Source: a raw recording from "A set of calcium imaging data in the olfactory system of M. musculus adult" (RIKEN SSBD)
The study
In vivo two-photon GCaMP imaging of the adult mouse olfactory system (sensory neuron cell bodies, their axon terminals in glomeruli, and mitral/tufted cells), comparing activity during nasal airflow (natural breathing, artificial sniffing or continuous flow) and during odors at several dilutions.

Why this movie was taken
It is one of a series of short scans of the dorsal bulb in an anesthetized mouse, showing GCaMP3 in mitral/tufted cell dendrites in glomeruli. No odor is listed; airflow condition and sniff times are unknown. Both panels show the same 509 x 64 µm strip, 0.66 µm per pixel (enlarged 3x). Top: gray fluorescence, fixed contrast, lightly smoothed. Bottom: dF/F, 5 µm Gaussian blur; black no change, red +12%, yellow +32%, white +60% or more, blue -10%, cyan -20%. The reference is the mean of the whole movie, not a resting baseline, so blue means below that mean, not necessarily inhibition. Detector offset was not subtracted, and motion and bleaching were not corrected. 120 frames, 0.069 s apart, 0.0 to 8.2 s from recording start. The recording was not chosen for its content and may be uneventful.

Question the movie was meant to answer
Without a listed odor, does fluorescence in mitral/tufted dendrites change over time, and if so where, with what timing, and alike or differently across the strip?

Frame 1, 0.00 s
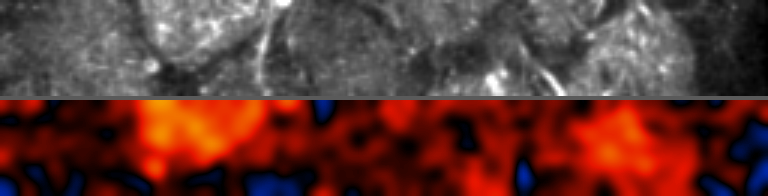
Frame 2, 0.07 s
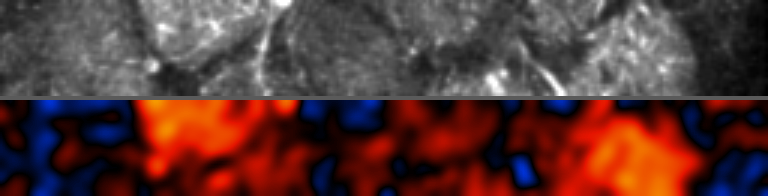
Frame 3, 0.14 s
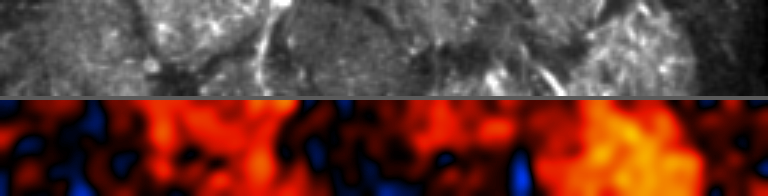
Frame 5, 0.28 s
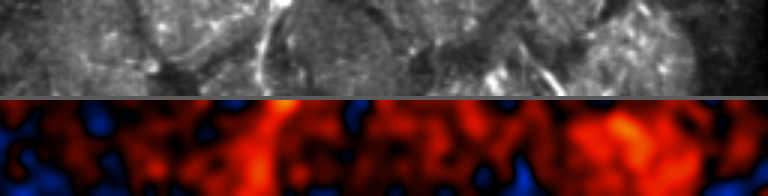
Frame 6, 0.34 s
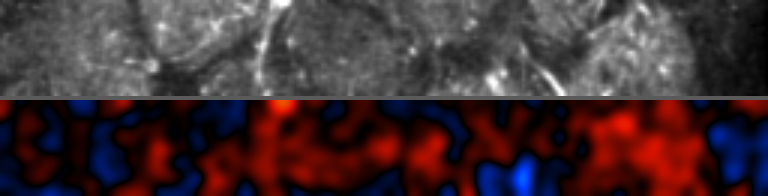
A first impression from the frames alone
Within the right tuft the lower margin leads both rise and fall: raster timing skew or a real intraglomerular sequence. Seen: just before or during whole-tuft rises the lower part is raised first (0.07, 0.41, 3.93, 4.20, 7.03 and 7.72 s; the notes put tuft peaks at 0.14, 0.48, 4.00, 4.28, 7.10 and 7.79 s). After peaks the lower part falls first while the upper part stays raised (0.28, 5.10, 5.37, 7.24 s). Several kymograph pulses look slanted in the same sense. Inference: if lines are scanned top to bottom, lower rows are sampled up to nearly one frame (69 ms) later, so a fast change shows at the bottom first. That would support a truly time-varying signal and would bias phase comparisons between upper and lower structures by tens of milliseconds. It is too small to create a half-cycle opposition at 0.35 s. The rival is a real lead of one part of the tuft, with different dendrites or axon entry recruited first, or tilted movement. The notes treat each frame as simultaneous.

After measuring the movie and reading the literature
Lower tuft "leads" mostly because it is scanned later
In this mouse smell-centre movie the lower part of one dendrite tuft appears to brighten and dim about 30 milliseconds before the upper part, most likely because the microscope draws each picture line by line, although one of two comparable movies did not show the lead.

Two things first. The decisive test, scanning the same tuft in the reverse direction, cannot be run, and one of two comparison movies came out against a uniform scan effect.

Seen: the right tuft pulses at about 2.9 Hz, in the breathing range, though no breathing trace exists to link them. Its lower half leads its upper half in 12 of 12 independent two-cycle windows, by 31.6 ms on average, or 2.12 ms per line [1.87-2.35]. Synthetic tufts without skew give zero. The reader's named frames agree in nine of ten cases, several within single-frame noise.

Inferred: most of this lead is the microscope's clock. If lines are drawn from the top, the bottom is recorded later and shows each change in an earlier-numbered frame. Eight of nine regions in this movie and four of four in movie 70 lean the same way, with pooled slopes of 1.80 and 1.90 ms per line; a second estimator gives 1.50 and 1.65. Frame periods imply a line time of 1.6-2.15 ms. The fast axis shows almost no slope, and the bottom of one frame resembles the next frame's top more than its own, which a real lead would also produce.

Against: movie 37 gives 0.15 [-0.65, 0.81], or 0.40 by the second estimator, and injected skew would have been detected there. One block is clearly reversed. Across 15 regions in three movies, 11 intervals lie above zero and none below, but six miss the expected line-time range, and two tufts of movie 70 differ clearly. Background can bias pooled slopes: one zero-skew control in this movie read 0.70. Above 3.2 Hz the lag is inconsistent. So a scan skew plus differing gradients within tufts, real or from mixed light, remains open. The claim covers this tuft and the sign in two of three strips, no wider.

The reader's second inference holds: after correction left and right tufts are still 182 ms apart in a 345 ms cycle, so their near-opposition is not a scan effect.

The source paper could not be opened. The nearest known work, PMC6823504, already describes serial sampling and the false lead it causes. What is left is a practical caution: rows in these strips differ in time by up to about 60 ms, so smaller vertical lags should not be read as biology without row timing.

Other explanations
1. Raster skew plus a real or mixed gradient within tufts (about 30%, overlaps the main explanation): for, unequal slopes between tufts, movie 37 near zero, right tuft 0.4-0.6 ms/line above 1.68 (12-18 ms over 28 lines). If line time were nearer 1.1 ms (the record's 'about 28 Hz' would need alternate frames to be missing), half the lead would be real; the 1.68 from full fields argues against. 2. Real sequence alone (about 8%): for, movie 37; against, most regions of two strips share the sign and size, and a serial scan must add some skew. 3. Movement (about 3%): vertical shift 0.017 px SD, apparent x shift at the rhythm 0.032 px (0.06 um); axial movement not measurable. 4. Noise or display smoothing (under 1% for the right tuft): zero-skew synthetic gives -0.02, row shuffles fail.

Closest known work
PMC6823504 (passages opened), nearest: serially scanned voxels have known times within a frame, and assigning a late sample to the start of its frame makes a response precede its true time by up to a frame; differs in using this to gain time resolution in flies and mammalian cortex. PMC7378796 (passages opened): sniff-locked calcium in anesthetized mouse bulb, sensory terminals and mitral/tufted cells, resonant scanning; no within-tuft lead in passages read. PMC6597857 (passages opened): inhalation-linked timing of bulb cell types at 15.5 Hz; no within-tuft lead in passages read. PMC6397951 (passages opened): 667 Hz random-access imaging of juxtaglomerular onset latencies, with odor. Left as new: only the size of the effect in these strips; no new biology.

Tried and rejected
Right-tuft-only effect: rejected (8 of 9 regions positive). Noise/smoothing: rejected for the right tuft. Bright first second as driver: rejected (2.35 without it). Raster skew as cause of the left/right half-cycle opposition: rejected; after 1.68 ms/line correction left -10, right -192 ms, 182 of 345 ms. Excusing movie 37 as too weak: rejected by injection. Dark right margin (2.3 ms/line) is not an independent control, it may carry scattered tuft light. Processing: the blurred dF/F panel was not used; light smoothing of the gray panel and averaging along x are symmetric and give zero in synthetic data; treating each serial scan as one instant is itself the excerpting step that could create the lead. One script failed on an indexing error and was rerun.

